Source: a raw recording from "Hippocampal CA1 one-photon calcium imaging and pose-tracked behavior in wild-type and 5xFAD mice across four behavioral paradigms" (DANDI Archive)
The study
A collection of 201 sessions from 47 wild-type and 5xFAD mice in three open-field paradigms and a contextual fear task, some with saline or MK-801, made for asking how CA1 cells represent place, movement, objects and context. Nobody chose this clip for what it shows; it may be uneventful.

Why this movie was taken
It is day 4 of 4 for wild-type male H01, 6 months old, freely exploring a 44 x 44 cm arena with four fixed objects; no drug is listed. Dorsal CA1 is imaged through a GRIN lens with a head-mounted miniscope; GCaMP6s brightens as calcium rises in neurons. Left: fluorescence, fixed contrast. Right: local dF/F above each pixel's 30th percentile, diffuse background removed, black 0 to white +13.4%; field-wide changes show only on the left. The clip runs 0 to 59.52 s, starting 6 s into the session; 169 frames, about 0.35 s apart, each averaging 7 raw frames, so faster changes are blurred. Pixels 2.22 µm; each panel about 850 µm wide. The authors motion-corrected it; bleaching is uncorrected; compression leaves blocky texture. Scored: object 1 at 26.4-27.4 s, object 2 at 31.3-32.6 s, rearing 53.5-54.1 s, centre 6.7-7.3 and 27.6-34.1 s; 2 s mean speed ranges from 1 to 20 cm/s.

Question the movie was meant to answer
Which cells change in fluorescence, when and where, and does this relate to the animal's speed, position or object visits?

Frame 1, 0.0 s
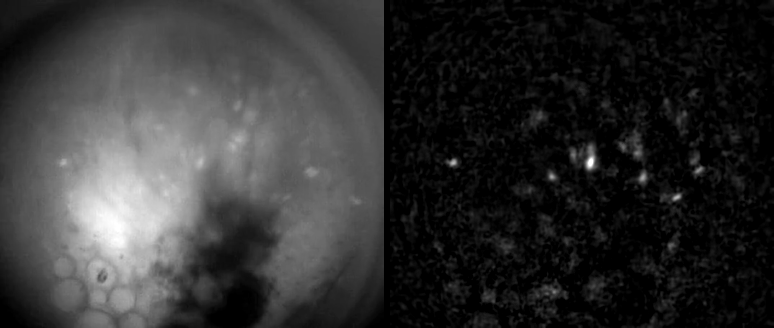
The tissue is dorsal CA1, where pyramidal neurons pack into a thin layer and receive input from CA3 and entorhinal cortex. In freely moving rodents, many of these cells fire in bursts within a particular part of the arena, the cell's place field, so few are active at once. Local inhibition helps keep that code sparse. Spikes open voltage-gated calcium channels, and GCaMP6s reports the calcium that enters; its decay takes around a second or more, so a bright cell may have fired a little earlier. The experiment asks whether these transients follow the mouse's position, speed or visits to objects, which should be familiar by day 4 if the layout was kept.

CA1 is now sparsely active. One neuron near the middle of the field stands strongly above its baseline, and about half a dozen scattered others are moderately raised. One frame cannot show whether they are rising or decaying. A cell near the lateral rim glows in raw fluorescence without a matching dF/F signal, so it is at its usual level, perhaps from high indicator expression or resting calcium. Softer patches are probably out-of-focus cells or neuropil. The dark area, perhaps blood or a vessel, hides any activity beneath it; the round bodies, some 60 µm across, are too large for neuronal somata and are probably bubbles or droplets.

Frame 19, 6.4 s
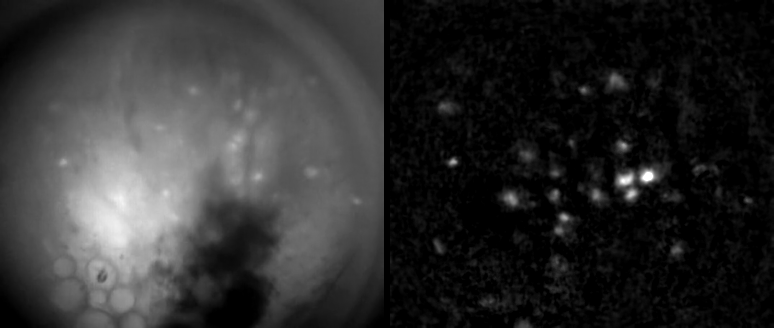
CA1's active set turns over within seconds, as expected when sparse cells fire in short bursts. The central neuron bright at 0 s has faded by 1.1 s, so it was probably already decaying. By 1.4 s three widely separated neurons reach or near the display ceiling together: one above the dark area, one toward the lateral cell's rim and one beside the dark area. A fourth, at the dark area's upper edge, follows at 2.1 s. Each holds its place and fades within one to two seconds, as bursts read by GCaMP6s should.

A neuron on the opposite rim from the lateral cell, on the round bodies' side, brightens from 1.1 s, falls back by 3.5 s, peaks again at 5.3 s and is falling now, which suggests two bursts rather than steady firing.

At the dark area's upper edge, one neuron rises from near baseline within about a second, and a neighbour already moderately raised brightens further. Neighbouring place cells need not share place fields, and a recent two-photon study found no clustering (PMC12933062), so their co-activity could be chance, shared input or optical overlap. The mouse runs along the wall at 7-16 cm/s, and one pass cannot tie these cells to position. Around 5.3 s the whole field brightens and the non-neuronal round bodies light up with it, so uneven background probably adds to the weaker signals then.

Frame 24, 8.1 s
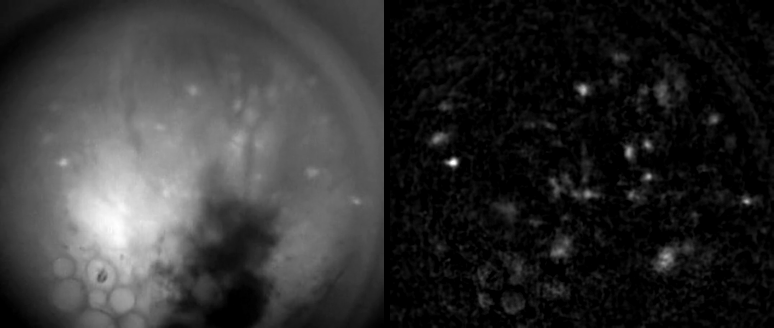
CA1 hands activity from cell to cell beside the dark area within about a second. Of the pair already bright at 6.4 s, one starts to fade while the other stays at the display ceiling to about 7.1 s. A third neuron just below them peaks at 6.7-7.1 s, and a fourth above them jumps from near baseline at 7.1 s, stays strong to 7.8 s and is decaying now. Staggered onsets argue against one shared background rise and fit separate bursts, perhaps place cells crossed in turn. The run overlaps the mouse's time in the centre (6.7-7.3 s), but the first pair rose before it, and this is one pass.

The rim neuron that I read as bursting twice brightens again at 7.8 s. The round bodies and the field's edge show faint signal too as the field brightens overall. A constantly bright cell on the opposite rim does not brighten against its surroundings, though, so a third burst is more likely than a focus shift. The broad glow beyond the dark area also appears then, and could be an out-of-focus cell or background.

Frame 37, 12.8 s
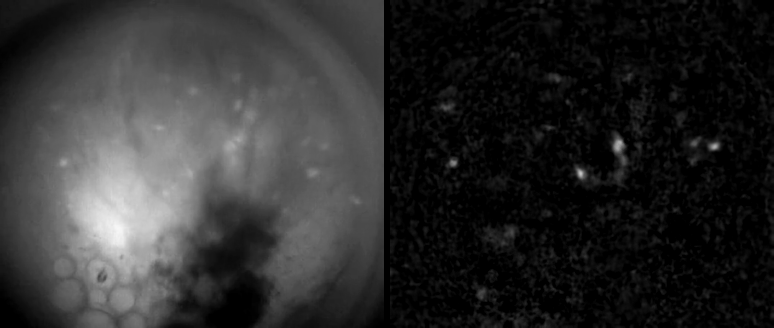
CA1's sparse turnover continues, with one wave while the mouse runs fast (about 19 cm/s from 8 to 10 s) and then single bursts. At 9.6 s several central neurons brighten with the rim neuron. The central neuron that was bright at 0 s fires again in the same place, is strongest at 9.9-10.3 s and is nearly gone by 11 s; a neuron near the dark area fades from 9.6 s over about a second. Clear single bursts in this recording halve in about a second or less, so these are plausible firing. The field also brightens and the round bodies show faintly, so background may inflate the weakest spots.

The clearest later burst comes from one neuron near the dark area's edge. It is near baseline at 11.3 s, strongly bright at 11.7-12.0 s and still partly raised in the same place now, as expected for a short burst followed by GCaMP6s decay. A second neuron above the dark area brightens as the first decays, and another toward the opposite rim rises too, again suggesting staggered bursts. The rim neuron, which had sunk by 11.3 s, is raised again.

No object or centre visit falls in this interval, so these bursts cannot be linked to either.

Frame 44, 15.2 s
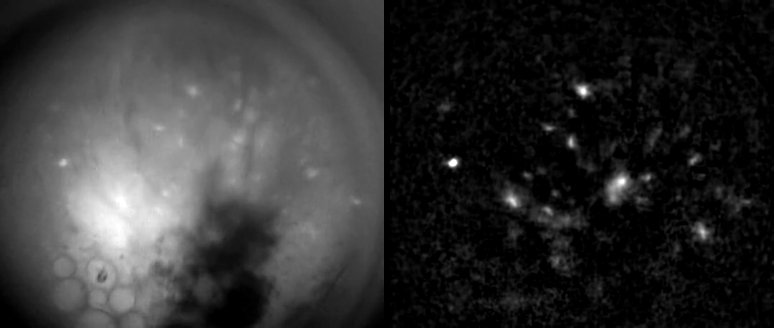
CA1 shifts to a new and larger active set, with older transients decaying as others start. The pair above the dark area and the neuron toward the far rim are strong through 13.5 s. By 14.2 s the pair has mostly faded and the far-rim cell is falling, while a separate elongated source nearby is bright, then fades by 15.2 s. The far-rim cell holds its position as this changes, so a simple image shift does not explain the switch.

The repeatedly active rim neuron climbs sharply by 13.5 s, then declines only slowly while the round bodies stay quiet, which now favours sustained or repeated firing, at least for this episode. A neuron farther above builds from 14.5 s and also brightens in raw fluorescence, as expected for calcium entry.

By 15.2 s a broad patch at the dark area's edge rises within a few tenths of a second, probably overlapping or out-of-focus cells. No object or centre visit explains the wider recruitment. The mouse is running along the wall, at about 13 cm/s to 14 s and then 18 cm/s, so speed or its place along the wall could contribute.

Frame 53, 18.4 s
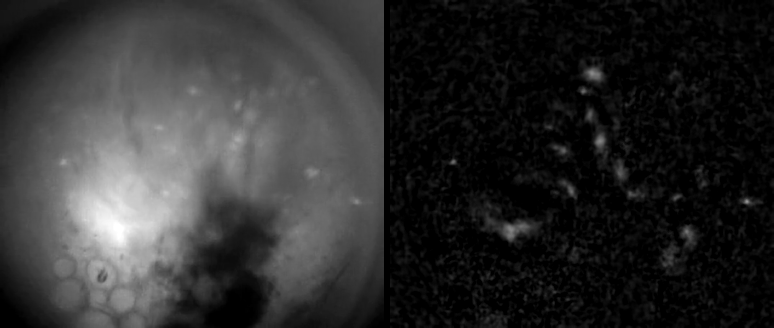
CA1's broad patch beside the dark area resolves into several overlapping neurons that fire in turn, supporting the earlier reading of overlapping cells. From 15.6 s a compact neuron at its lower edge rises, becoming the brightest there by 16.3 s, with a smaller neighbour also raised. Both lie where two of the cells that fired at 6.4-7.1 s lay, so part of that group is active again. By 17.0 s this lower signal has dimmed and spread to an adjacent source, and as that pair decays an elongated source above it strengthens to 17.7 s. These different time courses in fixed places fit separate bursts better than one background rise. The earlier pass reached the centre and this one runs along the wall, so zone alone does not explain the group.

The repeatedly active rim neuron is strong until 17.7 s, then sinks. In raw fluorescence it loses half its contrast in about a second, an ordinary GCaMP6s decay; the narrow dF/F scale makes it look abrupt. A small cell at the extreme opposite rim rises from 15.6 s to about 17.7 s.

The mouse runs at about 18 cm/s to 18 s and then slows to about 3 cm/s. The active set thins and the broad raw glow dims together, so slowing may contribute to both.

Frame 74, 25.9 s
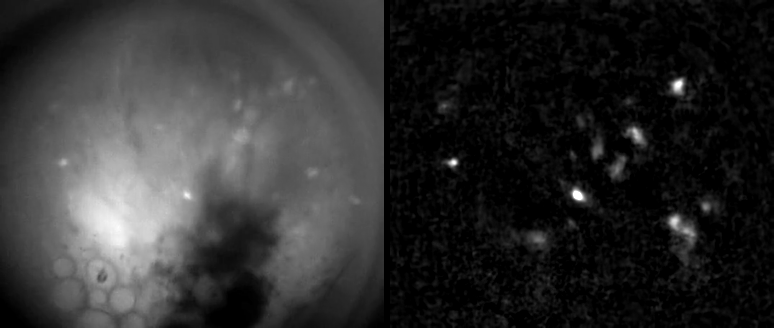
CA1 falls quiet as the mouse nearly stops (about 3, 1 and 2 cm/s from 18 to 24 s), leaving a few neurons in charge. The area of active signal is less than half that of the first 18 s, and the broad raw glow is about 8% lower, perhaps less neuropil activity or a change in the tissue's depth or blood flow.

One compact neuron near the dark area is the clear exception: it rises at 19.8 s, sags by 21.3 s, is strong from 22.0 to 23.7 s and has largely decayed by 25.2 s. That fits repeated bursts in a cell active during slow movement. A neuron beside the round bodies shows a separate transient, strong at 20.9-22.0 s and nearly gone by 23.4 s. Toward the opposite rim, another is bright at 24.8 s and stays so.

As movement picks up to about 6 cm/s, more cells join. The intense neuron near the dark area at 25.5 s is a different one, some 15 µm below the first, which is gone by then; the image has not shifted by that much. The rim neuron on the round bodies' side, silent from 19.5 to 24.8 s, returns at 25.2 s. A constantly bright cell on the opposite rim kept its contrast throughout, so this was silence rather than defocus. The wider recruitment precedes the object 1 visit (26.4 s), so it could reflect approach or renewed movement.

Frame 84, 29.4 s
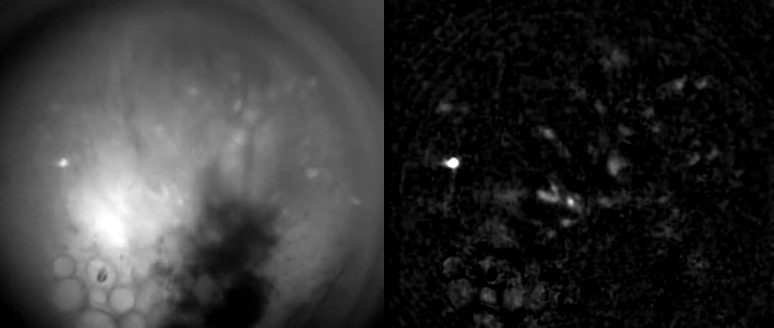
CA1 drops one active set around the object 1 visit (26.4-27.4 s), then recruits another as the mouse enters the centre (27.6 s). The compact neuron by the dark area and the overlapping group beyond it have largely decayed by 26.9 s, so their activity does not last through the visit. The neuron toward the opposite rim stays strong from before the visit to 28.3 s and then fades, so it is not tied to object contact alone.

A central neuron peaks at 27.6-28.0 s and has faded by half at 28.3 s. By then, several closely packed sources beside the dark area have risen together, most of them from near baseline within about 0.7 s. They hold their places to 28.7 s, then weaken unevenly, with one strengthening to 29.1 s, which suggests separate neurons starting together.

The rim neuron on the round bodies' side sinks by 27.6 s, then surges in raw fluorescence and dF/F by 28.3 s and stays bright. The constantly bright cell on the opposite rim does not brighten with it, so it is firing. The surge coincides with the mouse speeding up from about 6 to 11 cm/s as well as entering the centre, and these cannot be separated here. The round bodies' stronger signal now comes with a brighter raw glow, so background adds to the weaker spots.

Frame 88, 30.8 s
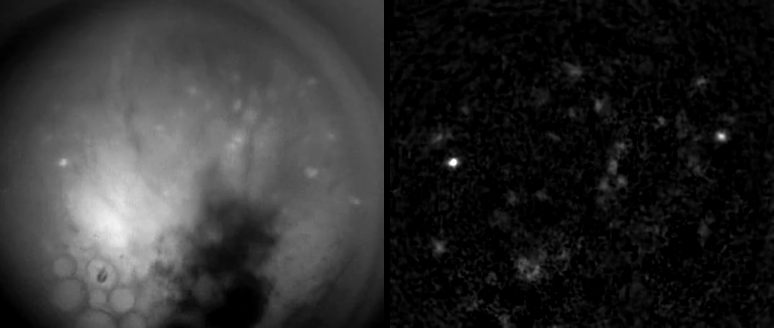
CA1 hands activity on within the mouse's stay in the centre, so simply being there does not hold one set of cells active. The packed sources beside the dark area decay, while a neuron above its upper edge strengthens by 29.8 s. A touching neighbour joins at 30.1 s, and both are weak now. These offset time courses fit separate bursts, perhaps as the mouse crosses different place fields.

A compact neuron farther toward the opposite rim appears abruptly at 29.8 s, is down by half at 30.5 s and gone now, about as fast as other short bursts here. Another, nearer that rim, then rises from near baseline and stays bright. It precedes object 2 contact (31.3 s), so approach or position could drive it, but one pass cannot tell.

The rim neuron on the round bodies' side stays bright as those bodies go quiet, declining only slowly, which strengthens the case for sustained or repeated firing. The mouse slows from about 11 to 3 cm/s here, and the broad raw glow dims with it, so a fall in movement-linked drive or in neuropil signal may add to the wider fading. The diffuse patch near the round bodies remains ambiguous.

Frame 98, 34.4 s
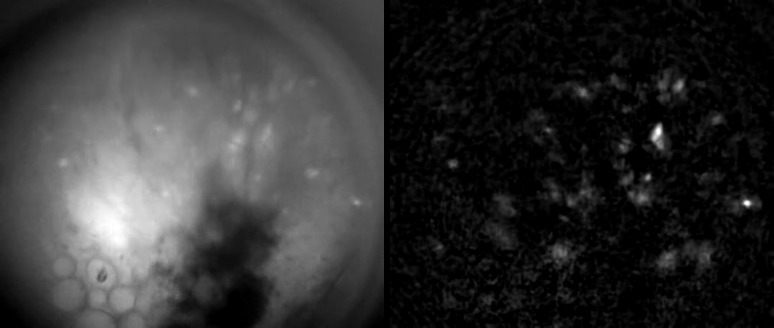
CA1 falls to its quietest so far during the object 2 visit (31.3-32.6 s), then recruits a larger set after it. One central neuron is the clearest exception: it is raised by 31.5 s, peaks at 31.9 s and is weak by 32.6 s, as a short burst would be. Its timing matches contact, but position could explain it equally well. The rim neuron on the round bodies' side has already dropped by 31.5 s and then levels off, and the neuron nearer the opposite rim decays during contact, so the visit sustains neither. The mouse is moving at only about 3-6 cm/s, which could account for the lull without the object.

By 33.3 s a compact neuron and a cluster above the dark area have risen, while the mouse is still in the centre. The compact neuron fades first as one cluster member brightens, which favours separate bursts. A neuron at the extreme opposite rim climbs steadily to 34.0 s and holds.

As the mouse leaves the centre (34.1 s) and speeds up to about 18 cm/s, an elongated source appears strongly in raw fluorescence and dF/F, in the place of the one seen at 14.2 s, so probably the same neuron. Diffuse patches and a brighter raw glow accompany it, so neuropil activity or defocus may inflate this wider recruitment.

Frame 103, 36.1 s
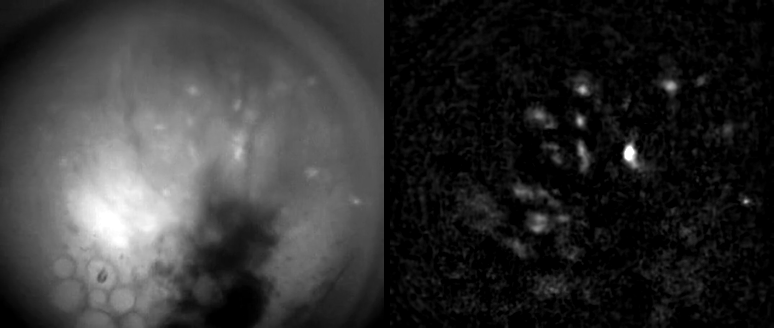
CA1 hands activity to a new set after the centre exit, while the mouse runs at about 18 cm/s and mostly along the wall, and the strongest response comes from one neuron above the dark area. It emerges at 35.8 s and is intense by 36.1 s in both raw fluorescence and dF/F, as expected for a burst bringing in calcium. It lies where the last cell of the 7-8 s run did, so the same neuron probably fires again.

Farther from the dark area, a neuron brightens by 34.7-35.1 s and stays raised. A neighbour below it appears at 35.4 s, and an elongated source lower still at 35.8 s. These staggered onsets, with the earlier cells holding their places, favour separate bursts over one background rise. The extreme-rim neuron gradually dims after 35.4 s, consistent with GCaMP6s decay.

The elongated source from 34.4 s is nearly gone by 35.4 s, fading in place as it did after 14.2 s, so a short burst is enough to explain it. The diffuse patches now accompany a brighter raw glow, so neuropil activity or a focus change could contribute. No object visit explains the handover; speed or a changing position along the wall could.

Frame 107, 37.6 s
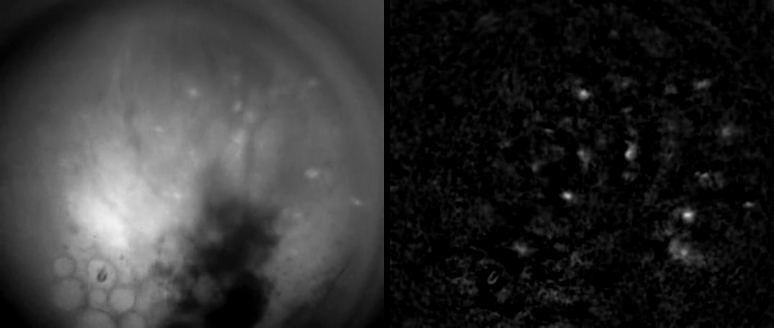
CA1's post-centre set winds down as the mouse slows from about 18 to 3 cm/s, and a smaller set starts on both sides of the dark area. The intense neuron above that area stays at or close to the display ceiling through 36.8 s, then falls by now, a plausible GCaMP6s decay after a burst. A neuron farther toward the rim peaks at 36.5 s and fades by 37.6 s, while the elongated source sharpens at 36.8 s and then weakens. The top neuron of that group holds on longest, so these cells do not share one time course.

On the far flank of the dark area, a compact neuron emerges at 37.2 s and strengthens now, with a diffuse neighbour below it; another neuron appears abruptly on the near side.

The diffuse patches fade with the raw glow, fitting falling neuropil signal or defocus. The mark inside one round body shows in dF/F because the bodies have slipped by less than 1 µm relative to the tissue. That can leave edge traces and may fray the intense neuron's remnant, but it is too little to create the new soma-sized signals, so the abrupt onset is probably firing. No object or centre visit accompanies this turnover.

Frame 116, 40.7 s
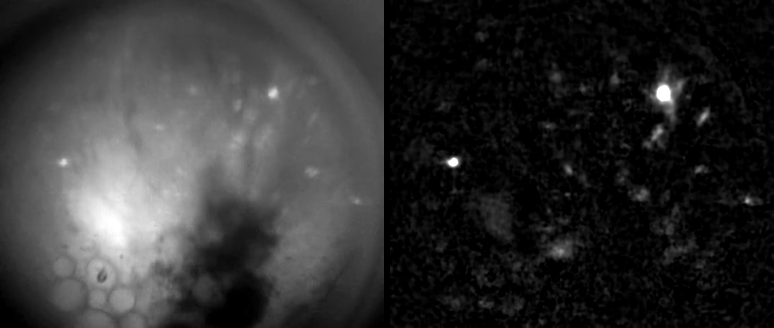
CA1 recruits a tight group of neurons almost together while the mouse moves at only 3-4 cm/s, then hands activity to single strong responders as it speeds up. By 38.3 s about eight closely packed sources above the dark area are raised, several rising sharply from near baseline within 0.7 s, which suggests shared input, perhaps a synchronous population event. They then diverge: some fade by 38.6 s, while two neighbours within the group strengthen and hold to 39.0 s. A packed group also rose together at 28.3 s, but those cells lay elsewhere, beside the dark area, so this is a different set. Slow movement as the mouse enters a corner would allow a ripple-linked event, which this recording cannot detect.

The near-side neuron that appeared abruptly at 37.6 s stays in place until 39.7 s, confirming real firing; two cells below it join at 38.6 s. As these decay, an elongated source toward the opposite rim peaks at 39.7 s, in the place of the one at 14.2 and 34.0 s. The rim neuron on the round bodies' side reaches the display ceiling by 40.4 s, and a neuron above the elongated source surges from modest to ceiling by 40.7 s. Both also brighten in raw fluorescence, as strong calcium entry would. The surge's halo is probably scattered light or neuropil. The mouse has now sped up to about 10 cm/s.

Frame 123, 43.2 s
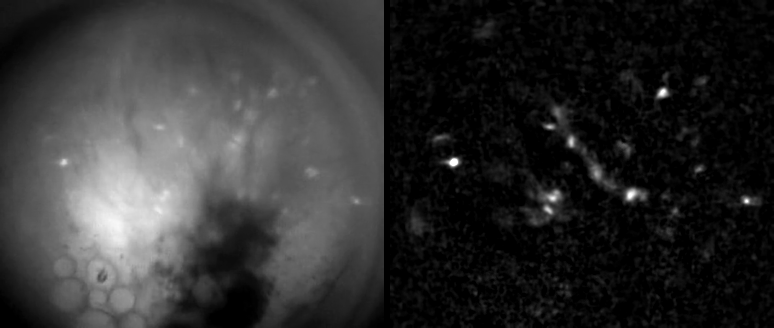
CA1's strongest burst winds down while a new set forms around the dark area. The surging neuron holds the display ceiling to about 42 s, then shrinks and dims to 43.2 s as its halo fades, consistent with GCaMP6s decay and scattered light around it. The rim neuron on the round bodies' side stays at the ceiling, so it probably keeps firing while the mouse moves at about 8-10 cm/s.

Central neurons flicker in turn, one peaking at 41.1-41.5 s. By 42.5 s a packed cluster between the round bodies and the dark area rises, then sharpens into separate sources. At the dark area's upper edge, a neuron beside one already active strengthens from 42.9 s, and the extreme-rim neuron climbs too.

A beaded curve some 250 µm long fills in by 43.2 s. CA1 pyramidal dendrites mostly run across the cell layer, so a single dendrite is unlikely unless the view is tilted; an interneuron process, aligned cells or a shifting vessel edge could explain it. The round bodies are quiet, arguing against a large image shift. No object or centre visit falls here.

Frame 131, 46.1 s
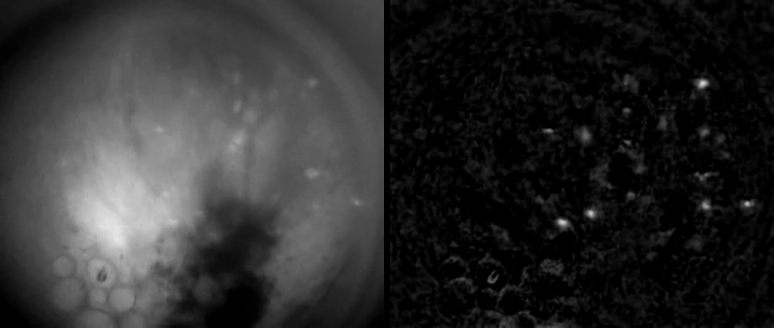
CA1 swaps its active set again as the mouse slows to about 3 cm/s, led by one neuron at the dark area's upper edge. It is near baseline at 43.6 s and at the display ceiling by 44.3 s, then declines over about a second and a half, as expected for a short burst followed by GCaMP6s decay. As it fades, a neighbour peaks at 45.3-45.7 s and is already falling now. On the far flank, three separate neurons strengthen by 44.3 s; the upper and lower ones stay clear until now while the middle one weakens.

The beaded curve was probably not one structure. A compact source brightens within it at 43.6 s, and this lasts to 45.0 s, while the fainter links fade from 44.3 s. That fits a neuron overlying processes, aligned cells or a vessel edge. The round bodies' outlines appear at 44.3 and 46.1 s because the bodies slip by about 1 µm relative to the tissue, too little to abolish soma-sized signals. The rim neuron on the round bodies' side loses half its raw contrast in about a second from 43.9 s, an ordinary decay, as the mouse slows. The far-flank signals outlast the strongest outlines, which also favours real firing. No object or centre visit explains the switch.

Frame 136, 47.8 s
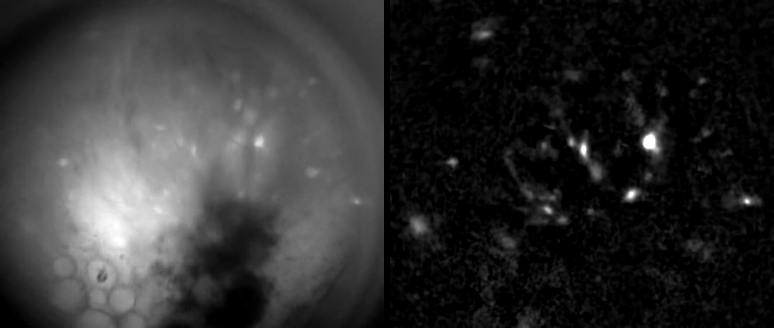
CA1 calls back much of the set that fired three to four seconds earlier, then recruits a strong burst beyond it. The edge neuron that led at 44.3 s fires a second time, peaking at 46.4-46.8 s and gone now, while the neighbour that peaked at 45.7 s simply decays. Another edge neuron, active until 45.7 s, rises again at 46.8 s and holds at the ceiling from 47.1 s. Above them, a central neuron peaks at 46.4-46.8 s, then a source some 30 µm below takes over by 47.5 s, in the place of the compact neuron seen within the curve at 43.6 s. The faint curve returns with it. Recurrence in fixed places points to the same cells, or the same aligned cells and processes, being driven again. The mouse stays by the wall at about 3 cm/s until it reaches a corner (47.8 s), so it may have remained near one place.

Above the dark area's edge, a further neuron jumps from near baseline to the display ceiling within one sample now, in raw fluorescence too, as a burst would.

The upper and lower far-flank neurons fade by 47.5 s. Diffuse patches return as the raw glow brightens, so neuropil activity or a focus change may contribute to the weaker signals.

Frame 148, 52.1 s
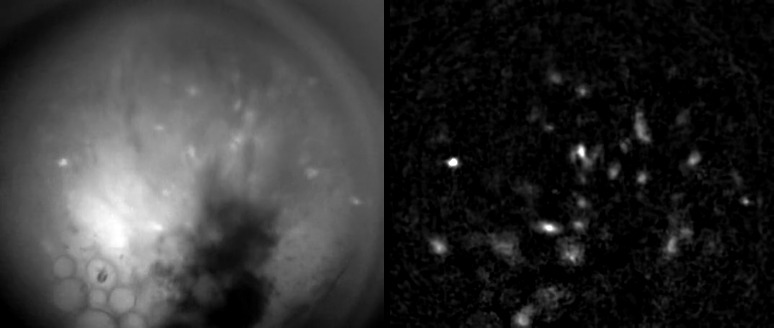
CA1's strong burst decays as one neighbour fires, then a separate group is recruited. The ceiling-bright neuron above the dark area is strongest at 48.2-48.5 s, falls steadily in raw fluorescence and is gone by 50.7 s, a plausible GCaMP6s decay; an adjoining source, perhaps a second cell, stretches its remnant. A neuron between it and the fading edge cell appears at 48.2 s and peaks at 48.9-49.2 s. The order does not sweep in one direction across the tissue, consistent with the absence of any mapping of place onto CA1 cell position in open-field recordings (PMC12933062).

The rim neuron on the round bodies' side reaches the ceiling by 48.5 s and stays there, bright in raw fluorescence too, which favours repeated firing over a single decay.

A neuron at the dark area's edge flares at 50.3 s and far-flank neurons peak around 50.7-51.0 s. By 51.4 s a central pair, its neighbours and an elongated source have risen together, perhaps through shared input, but only one of the pair strengthens to 51.7-52.1 s. A compact neuron nearer the round bodies then appears. This widening comes with the mouse's fastest running (about 20 cm/s from 50 to 52 s) and a brighter raw glow, so movement-linked drive, neuropil activity or defocus may all add to it.

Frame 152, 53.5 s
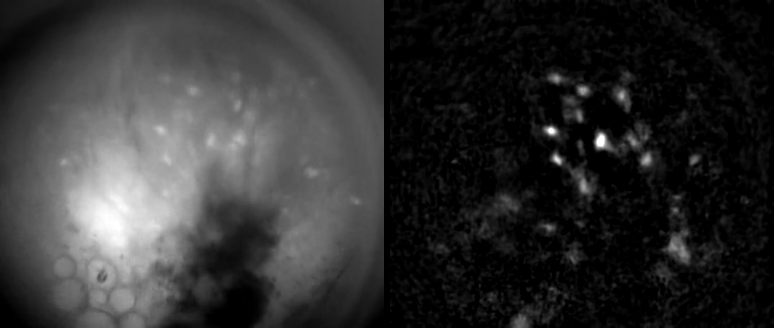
CA1 replaces the central pair with a new upper group just before rearing is scored (53.5 s). As the pair fades, the elongated source peaks at 52.4 s. At 53.1 s several separate neurons brighten within one sample: two to the side of the pair, one between the pair and the elongated source, a cluster, and a neuron below it that had started to rise at 52.8 s. They then diverge: the middle one reaches the display ceiling, the lower one weakens, and the two side cells stay raised. Near-simultaneous onset fits shared input, and the later divergence fits individual firing. They could reflect preparation to rear, a change in position or speed, or chance; one rear cannot separate these.

The compact neuron near the round bodies decays over about a second without moving, which argues against a large sideways shift. The elongated source also fades over about a second, still visible at 53.1 s, and the rim neuron on the round bodies' side halves in raw fluorescence in about a second from 52.4 s. A constantly bright cell on the opposite rim keeps its contrast, so these are ordinary GCaMP6s decays, made to look abrupt by the narrow dF/F scale, rather than a focus change. The switch is therefore mainly a change in which cells fire.

